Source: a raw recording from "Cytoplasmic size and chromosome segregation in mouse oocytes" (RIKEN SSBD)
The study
The authors artificially halve or double the cytoplasm of mouse oocytes, film controls alongside, and ask whether cytoplasmic size affects the acentrosomal spindle and the chromosomes in meiosis I.

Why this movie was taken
It is one of many recordings collected to compare oocytes of different cytoplasmic size; whether this one is halved, doubled or control was not recorded. Left panel: confocal fluorescence, a maximum projection of 11 planes 4 µm apart, so depth is lost. Green (EGFP channel) is probably spindle microtubules and magenta (mCherry channel) probably chromosomes; both are inferred. Right panel: transmitted light, middle plane only. 0.119 µm per pixel, field 53 µm, so not all of the cell need be in view. 200 frames, about 5.04 min apart, 0 to 1003 min; 26 are missing and black. The stage at the first frame is not recorded. Whole-field jumps are probably microscope re-centring. Images are smoothed, gamma 0.8, with fixed contrast per channel, so a weak channel can show mostly background; bleaching is uncorrected.

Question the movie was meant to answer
How do the spindle and chromosomes behave over time in this oocyte, for comparison across cytoplasmic sizes?

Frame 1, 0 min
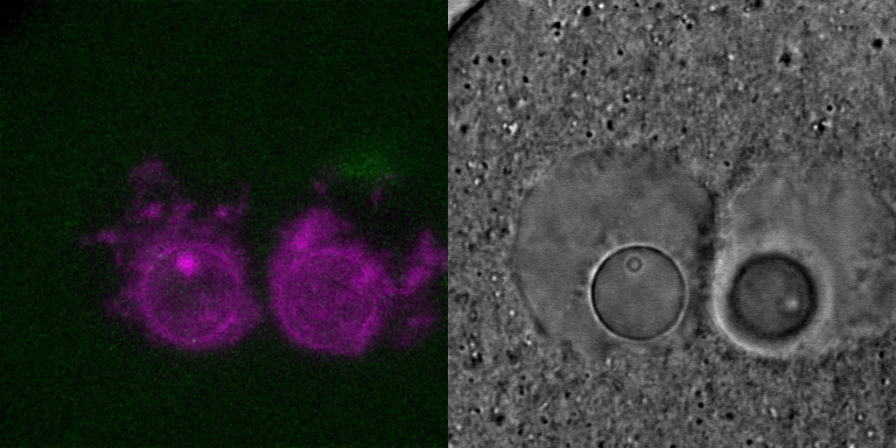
This is a mouse oocyte at the germinal vesicle stage, still arrested in prophase of meiosis I. When the arrest lifts, the nuclear envelope breaks down, the chromosomes condense, and microtubules nucleated by acentriolar organizing centres and around the chromosomes build a spindle without centrosomes. That spindle must align the bivalents, move to the cortex and segregate homologues into a large egg and a small polar body. The study asks whether cytoplasmic volume alters how well this works.

Unexpectedly, two germinal vesicles lie side by side, each roughly 24 µm across with one large nucleolus, and the granular cytoplasm shows no membrane between them. Two oocytes have probably been fused, which would fit a doubled cytoplasm, although a naturally binucleate oocyte is possible. Both envelopes still look intact: smooth nucleoplasm excludes the organelles, and the presumed microtubule marker is dimmer inside the nuclei.

The presumed chromatin rings both nucleoli, with scattered clumps beyond. This surrounded-nucleolus arrangement is known from fully grown, transcriptionally quiet, meiotically competent oocytes. No spindle exists yet. One diffuse patch of presumed microtubules at the edge of one nucleus is probably an organizing centre. If both nuclei share this cytoplasm, two chromosome sets may have to meet in one spindle.

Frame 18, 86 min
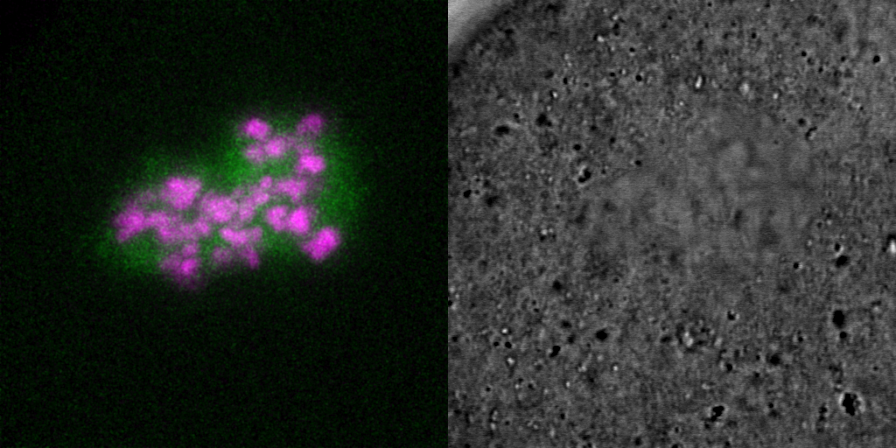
The oocyte has resumed meiosis and is gathering both chromosome sets into one early spindle. The two germinal vesicles break down almost together: at 40 min both nucleoli persist while the chromatin sharpens into threads, and by 50 min nucleoli and nuclear outlines are gone. This synchrony fits one shared cytoplasm in which CDK1-cyclin B, known to drive this step, probably rises around both nuclei at once.

The chromosomes condense into two dense masses by 50-55 min and join by 60 min, so the sets do share a cytoplasm. By 86 min they have shortened into compact bodies, probably bivalents, many resolvable. Two full sets would give 40, but overlap in projection prevents a count.

The presumed microtubules, faint at 55 min, thicken around the chromosomes into a continuous cloud, consistent with nucleation by chromosomes and organizing centres. They probably help draw the sets together, though collapse of adjoining nuclei could contribute. Neither clear poles nor a metaphase plate exists yet.

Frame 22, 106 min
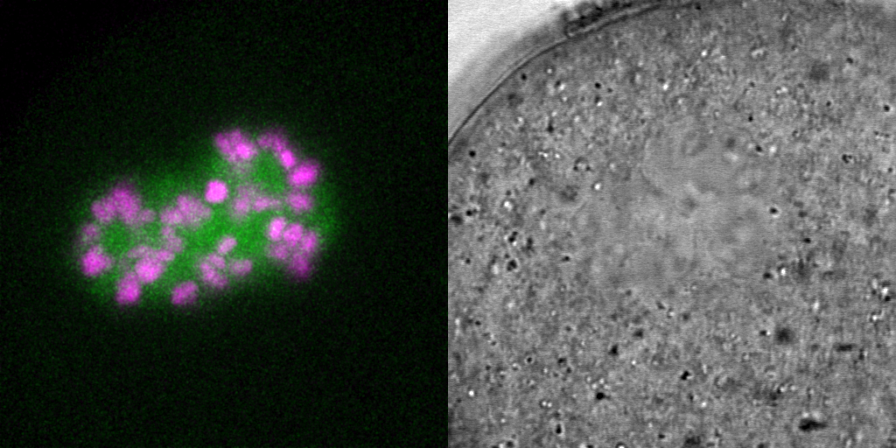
The growing microtubule mass is pushing the chromosomes apart and outward, the usual next step in assembling an acentrosomal spindle. At 86 min chromosomes crowd the middle of the cloud. By 101 min gaps filled with presumed microtubules have opened between them, and by 106 min these are brighter and many chromosomes ring them in loose arcs. The whole group lengthens only from about 26 to 29 µm, so this is mainly internal rearrangement. In other mouse oocytes, chromosomes move to the surface of a microtubule ball before forming a belt around the elongating spindle. Chromokinesins pushing chromosomes along microtubules probably contribute here too. Those still appearing central may lie above or below the mass in this projection.

The cloud also becomes more eccentric in the cell: the distance from the chromosomes' centre to the cortex in view falls from about 33 to 27 µm. This may be early movement toward the cortex, although a change of depth within the round oocyte would also bring its outline closer.

The array remains lobed and notched, with several chromosome-ringed spaces, so the two sets share a continuous cloud but are not yet one well-organised spindle. Poles, bipolar axis and plate are still absent.

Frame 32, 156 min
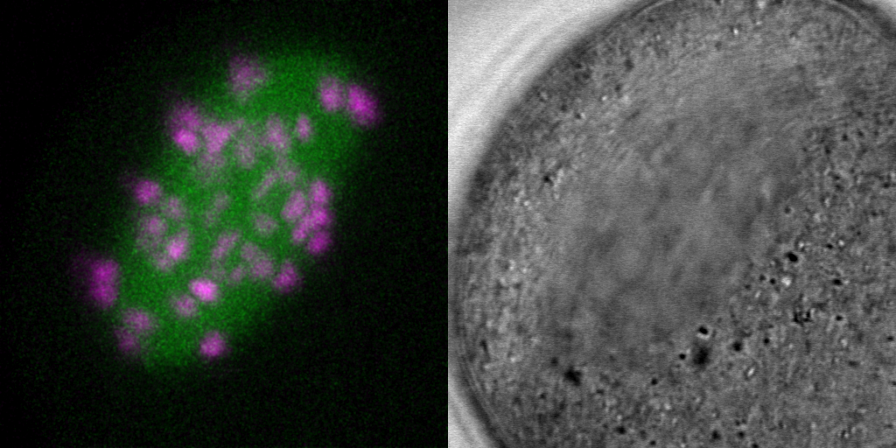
The microtubule ball is turning into a single elongated spindle, the first sign of a bipolar axis. Around 116 min the presumed microtubules fill a bright centre ringed by chromosomes. The notches then close, and the array lengthens from about 30 to 40 µm by 146 min, then nearly stops growing. Kinesin-5 sliding antiparallel microtubules drives such elongation in mouse oocytes (PMC12457643) and probably does so here. Control spindles average about 34 µm when first bipolar (PMC7341875), so this one is long, but a single-nucleus oocyte in this dataset reaches about 37 µm, so two chromosome sets need not be the cause. Over 30 chromosome bodies now resolve, against about 20 in the single-nucleus oocytes, so more than one set is present.

The spindle does not keep the line that joined the two sets: its axis swings about 40° at 116-136 min and ends roughly parallel to the nearby cortex. The chromosomes' centre comes to lie about 23 µm from that cortex by 116 min and gets no closer.

By 146-156 min some central chromosomes look like thin rods along the long axis, probably bivalents pulled toward opposite ends. Alignment lags: chromosomes remain scattered along nearly the whole length, with no plate, and the ends remain broad, so poles are poorly focused.

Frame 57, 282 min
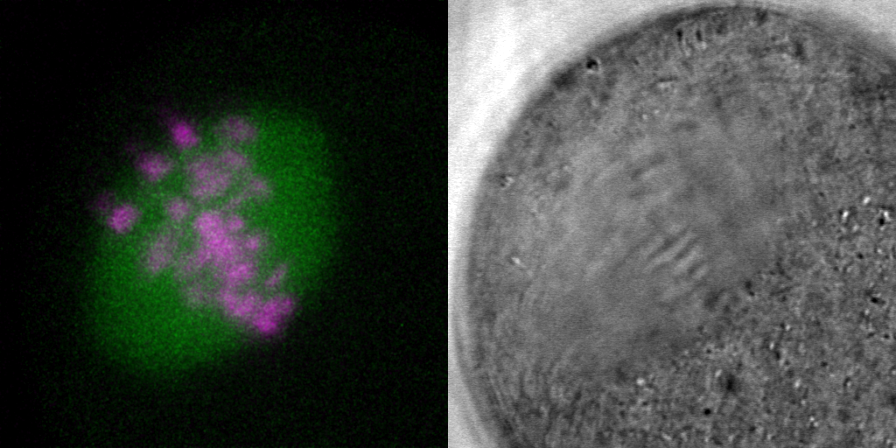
The spindle is now congressing its chromosomes, which change from a scatter along nearly its whole length to a loose belt across the middle. At 176-197 min they are still widely spread, some near the ends. By 242 min both ends are largely free of chromosomes, and by 262 min most have gathered in a band across the long axis. Chromokinesins and CENP-E, known to drive congression, probably act as kinetochores gain attachments to both poles.

The spindle shortens as they gather: it stays near 40 µm until about 220 min, then falls to about 35 µm by 252 min while its width barely changes. Inward pull through newly attached bivalents may now balance outward sliding. Single-nucleus oocytes of this dataset also shorten after an early long phase, so the change is not peculiar to two chromosome sets.

At 282 min, transmitted light resolves parallel rods along the spindle axis, probably bivalents under tension from opposite poles. The belt is not a finished plate: it is tighter on its inner side and fans out toward the cortex, where several chromosomes remain off-centre, although tilt could exaggerate this. The ends are still broad. No separation of homologues is visible, and the axis remains roughly parallel to the nearby cortex.

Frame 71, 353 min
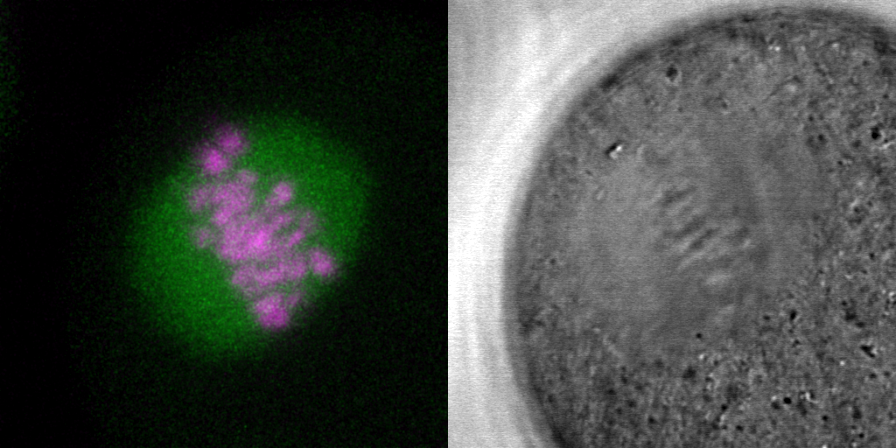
The spindle brings in its last outlying chromosomes, but the plate stays loose. The bivalents stranded toward the cortex at 282 min are drawn in over about 35 minutes, and by 318 min nearly all lie in one narrow band across the spindle. Their movement relative to their neighbours supports real misalignment earlier, not just tilt. At 338-353 min the belt is broader again and one or two chromosomes sit toward the inner pole. Attachments are probably still being corrected, a process known to involve Aurora kinases in mouse oocytes, and bivalents may oscillate.

The microtubule array keeps shortening, from about 35 to 30 µm, and looks rounder. It shrinks steadily while the belt first narrows and then widens, so tilt alone explains the change poorly and the spindle is probably truly shorter.

Parallel rods persist along the axis and no homologues separate, consistent with APC/C still being restrained, probably by the spindle checkpoint. The spindle has neither clearly approached the cortex nor turned toward it.

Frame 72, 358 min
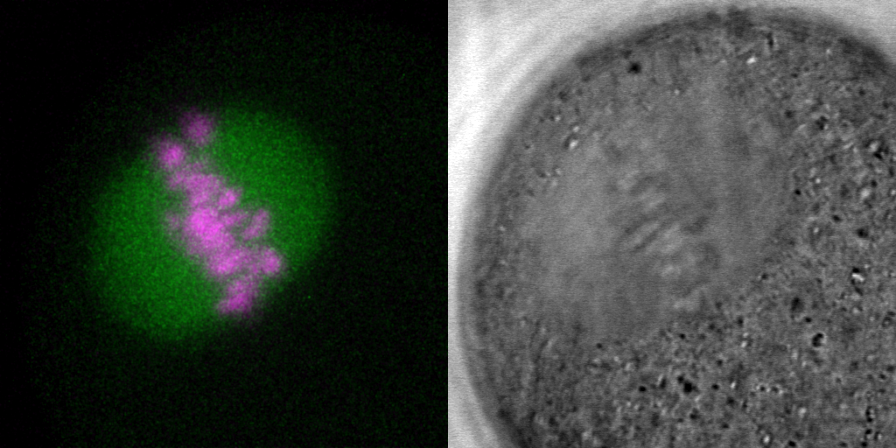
The spindle is still holding its bivalents in a loose prometaphase-to-metaphase belt, and little changes over these five minutes. The belt looks slightly narrower, with the few chromosomes that sat toward the inner pole now lying closer to the main band. This could be a small corrective movement as kinetochores balance pull from both poles, but a slight roll of the spindle would look the same in projection. The two chromosomes at the belt's cortex-facing edge remain a little apart from the rest, at the margin of the microtubule array.

The whole oocyte shifts in the field and the spindle shifts with it by nearly the same amount, so this is not migration toward the cortex. The array stays broad and rounded, its axis still roughly parallel to the nearby cortex. Parallel rods persist in transmitted light and no homologues separate, so anaphase has not begun.

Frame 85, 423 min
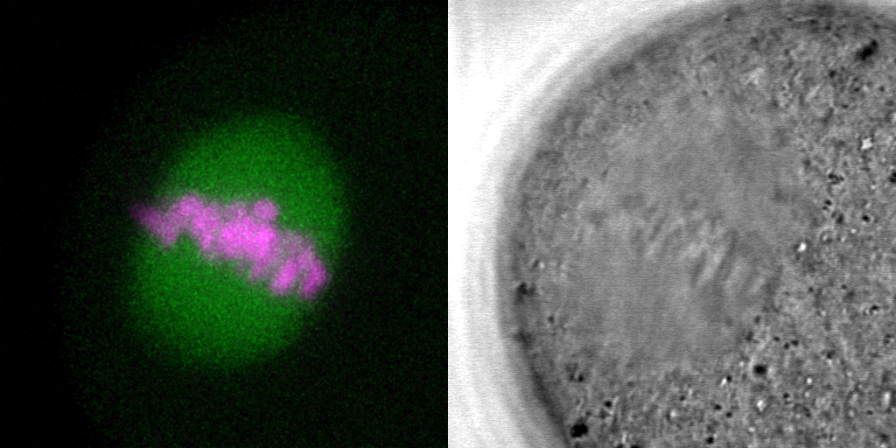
The spindle is still correcting its chromosome alignment and reaches a more continuous metaphase belt, without starting anaphase. At 368 min one bivalent at the belt's deep edge sits about 5 µm off toward a pole, but it is drawn back by 378 min and lies in line by 393 min. This brief excursion is probably a kinetochore losing or changing an attachment and then regaining balanced pull. On the cortex side, one straggler remains apart until about 403 min and has joined the belt by 418-423 min. A few bivalents still protrude from it, so alignment is better but not perfect. Transmitted light shows a more regular row of parallel rods, consistent with bivalents under tension.

Belt and spindle turn together by roughly 35-40°, mostly after 393 min. The long axis stays roughly parallel to the nearest cortex and about as far from it, so oocyte rolling may explain much of the turn. Neither migration nor a pole turning toward the cortex is evident. The array remains broad, about 30 µm long.

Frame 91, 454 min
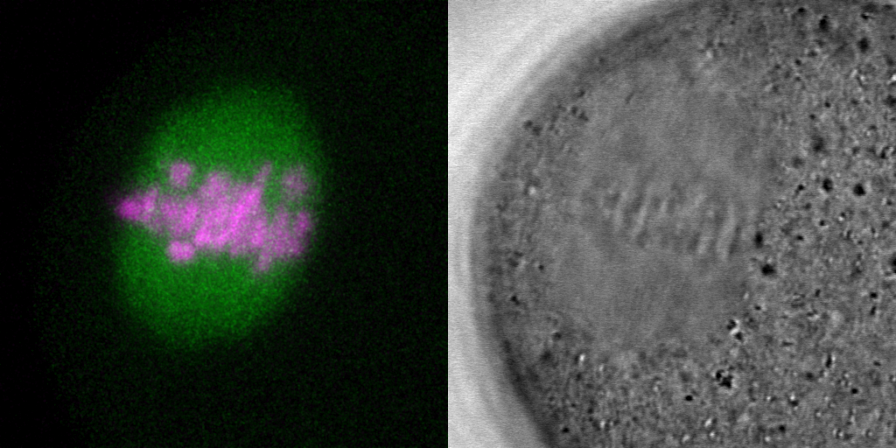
The spindle is losing some of the alignment it had reached by 423 min, so that compact belt was not a stable metaphase plate. By 438 min the chromosomes spread along the spindle axis and more become individually visible. The belt partly tightens at 444-449 min, but at 454 min two compact bodies lie off opposite faces of its cortex-side half, and a third stands apart near its deep edge, where the gap has widened since 444 min.

Tilt may explain some of the broadening, but not bodies shifting relative to their neighbours. They are probably bivalents whose kinetochore attachments have become unbalanced. The opposite pair could instead be homologues from one bivalent separating early, which this projection cannot settle.

Transmitted light still shows a regular row of parallel rods across the middle, so most bivalents probably remain intact and under tension, with no general anaphase. The array stays about 30 µm long, and its distance from the cortex barely changes.

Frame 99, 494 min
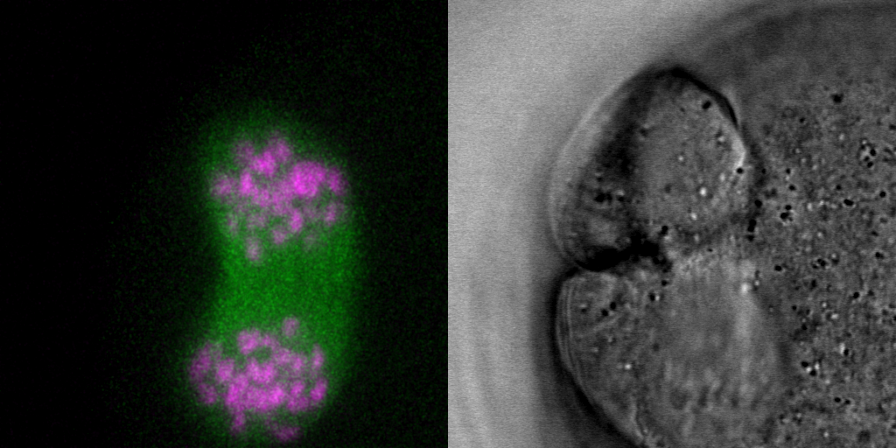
The oocyte enters anaphase I: each bivalent splits and homologues move to opposite poles. The belt first loosens at 459 min, then tightens again by 474 min, so the off-belt bodies at 454 min were more probably misaligned bivalents than early-separating homologues. By 479 min the bivalents are long rods along the axis, under strong tension. Between 484 and 489 min they separate, probably as APC/C activates separase, which cleaves arm cohesin. The sets are about 13 µm apart at 489 min, with several chromosomes trailing between them, and about 22 µm apart at 494 min. The stragglers have then mostly rejoined, leaving a nearly clear midzone. The spindle also lengthens, so midzone sliding probably adds to poleward pull.

Cytokinesis starts within five minutes: the smooth cortex of 489 min is deeply furrowed between the sets by 494 min, bulging beside each. Probably midzone signals and cortical actomyosin drive this. The spindle has not visibly migrated or turned perpendicular, so a large polar body is possible. Segregation accuracy cannot be counted here.

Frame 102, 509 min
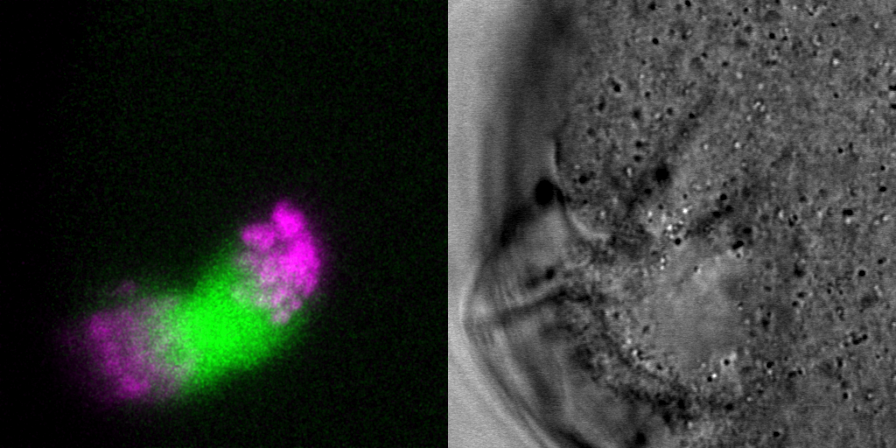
The anaphase spindle is turning so that one chromosome set faces the cortex, rescuing much of the asymmetry it lacked at anaphase onset. Its axis lay nearly parallel to the cortex at 494 min, tilts by about 15° at 499 min and has turned roughly 55° by 509 min, while the sets stay about 20-24 µm apart. Paired cortical bulges give way to one cone-shaped protrusion over the outer set, and the inner set is now deeper in the cytoplasm. In mouse meiosis II, a parallel spindle likewise rotates when the ingressing furrow pushes its middle inward while polarised cortex attracts the chromosome sets, so that one set wins (PMC8448345). Something similar probably acts here, since simple rolling would not replace two bulges with one.

The presumed midzone microtubules narrow and brighten, probably as antiparallel bundles compact under the ring. The inner chromosomes clump; the outer set's blur may be defocus. The midzone remains continuous, so abscission has not occurred.

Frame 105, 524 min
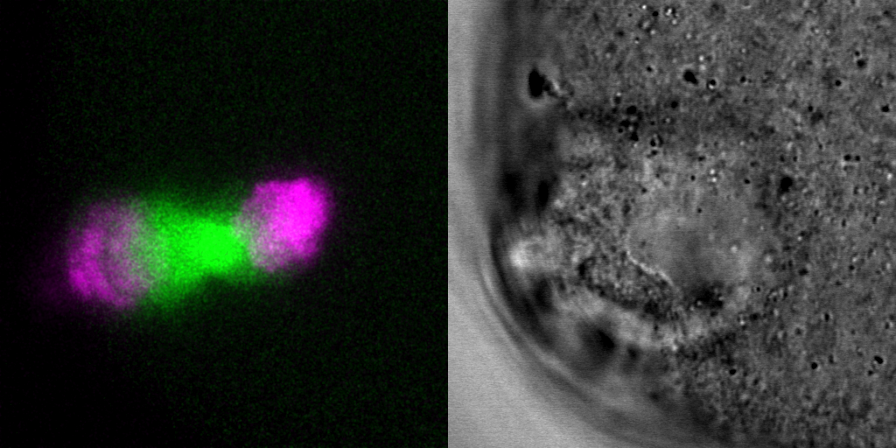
The oocyte is completing the spindle turn and entering telophase I, with one homologue set facing the cortex and the other directed inward. The axis turns roughly another 20° and now lies nearly perpendicular to the cortex, while the sets stay about 22-23 µm apart. The outer set keeps its place relative to a dark cortical landmark as the inner set swings about 8 µm around it, so this is a real turn rather than whole-cell rolling.

The presumed midzone microtubules narrow to a bright waist near the inner set and flare toward the outer one, probably because the contractile ring is gathering antiparallel bundles at the polar body's neck. The inner chromosomes merge from separate lumps into a compact mass, as in telophase; the outer set remains blurred. In transmitted light, the pointed protrusion has become a rounder, granular outgrowth with a line that may be furrow membrane. Its full outline is unresolved and the midzone still continuous, so neither polar body size nor abscission can be judged.

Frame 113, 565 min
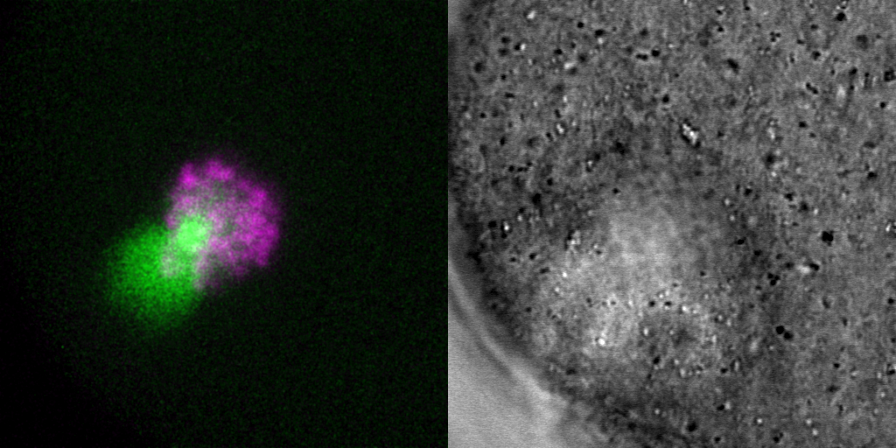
The oocyte is passing from telophase I toward meiosis II without visibly rebuilding a nucleus around the inner chromosome set. That set spreads from about 10 to 14 µm across, and its fused mass becomes a ring of compact bodies, probably dyads separating from one another. Oocytes are known to skip interphase here because CDK1 activity rises again. Part of the opening is probably viewpoint: between 549 and 565 min the oocyte seems to have rolled or shifted in depth, turning the ring more face-on.

Through 549 min the sets draw slightly closer in projection, from about 22 to 18 µm, so poleward separation is over. The presumed midzone microtubules keep narrowing to a bright waist beside the inner set, leaving a compact spot by 565 min, probably a midbody. Transmitted light shows a folded outgrowth over the outer set at 549 min, consistent with polar body formation. By 565 min that set is undetected, with only a microtubule haze on its side. It probably left the imaged depth, so abscission and polar body size remain unresolved.

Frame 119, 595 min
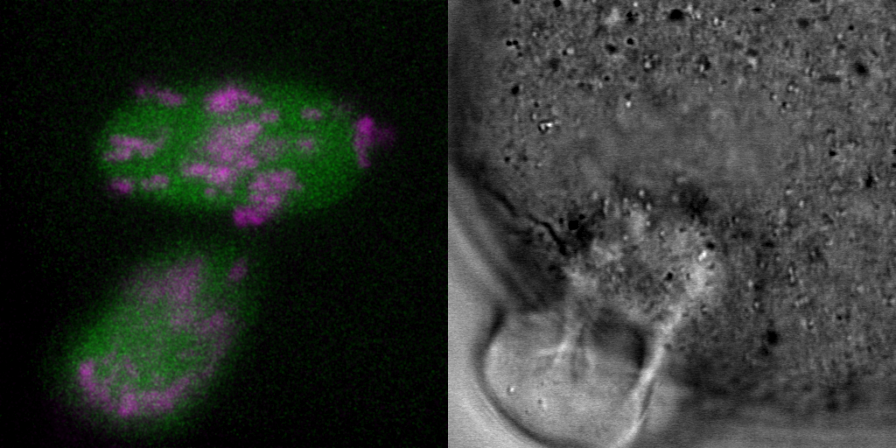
The oocyte is dismantling the anaphase midzone and building a meiosis II spindle around the inner chromosome set without passing through a nucleus. The bright waist fades by 575-585 min as presumed microtubules spread among the inner chromosomes. That array elongates from about 18 µm to 30 µm or more between 575 and 585 min, then slows near 32 µm. A change of viewpoint may contribute, but chromosomes also disperse along it and at both ends, so this is prometaphase without a plate. Kinesin-5 sliding probably outpaces stable kinetochore attachment.

The outer set reappears at 585 min, supporting the earlier view that it had left the imaged depth. Its chromosomes come to lie around a second, rounder array about 25 µm long, so its surroundings probably also keep high CDK1 activity. By 595 min a dark gap separates the arrays, and transmitted light reveals a clear, rounded outgrowth with membrane-like folds. This is probably part of a large polar body, but its boundary and abscission remain unresolved.

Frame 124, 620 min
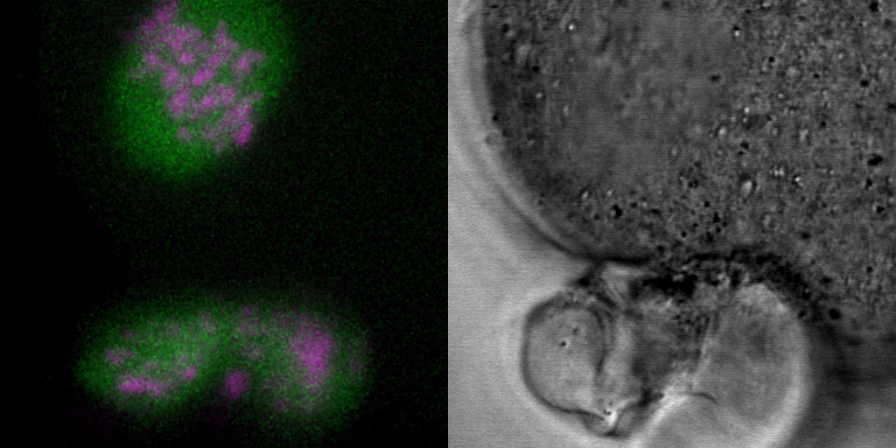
The oocyte is congressing its meiosis II chromosomes. Those at the spindle's far end move inward by 610 min, and by 620 min nearly all lie in a broad, loose band across the middle, leaving both polar regions mostly clear. The presumed microtubule array also becomes stubbier, from about 33 to 28 µm long by 615 min. Kinetochores are probably gaining attachments to both poles that resist outward sliding, although tilt could contribute. The axis turns about 50° and the arrays move apart; spindle rotation and rolling are hard to separate.

The outgrowth is now clearly a large polar body, over 30 µm across. A dark boundary separates it from the oocyte in the middle plane, but abscission remains unproven. Its membrane buckles and then rounds into lobes, probably through cortical actomyosin contraction. The array inside lengthens and bends around a notch, with chromatin mainly at opposite ends and one body near the notch. This could be fragmentation or attempted division, but chromosome segregation is not established.

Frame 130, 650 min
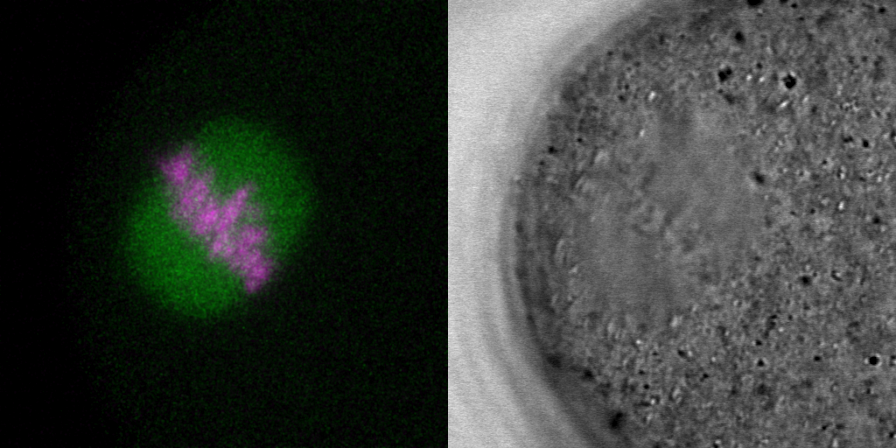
The meiosis II spindle is turning its loose band into a metaphase II plate. By 650 min the chromosomes narrow from about 10 µm to roughly 5 µm along the spindle axis, while the plate is about 21 µm across, a size that fits two chromosome sets sharing one spindle. Sister kinetochores are probably gaining balanced attachments to opposite poles. Alignment is not complete: one chromosome protrudes toward the deeper pole at 630-635 min, that side is smoother at 640 min, and another projection stands out at 650 min.

The presumed microtubule array is now a broad barrel about 24 µm long, with blunt poles and its axis oblique to the nearby cortex. Sisters have not visibly separated; mouse eggs are known to arrest here, with Emi2 restraining APC/C, but a lasting arrest is not yet shown.

At 625 min the polar body's array is still stretched, with chromatin mainly at opposite ends. It then leaves the field, so its fate and abscission stay unresolved.

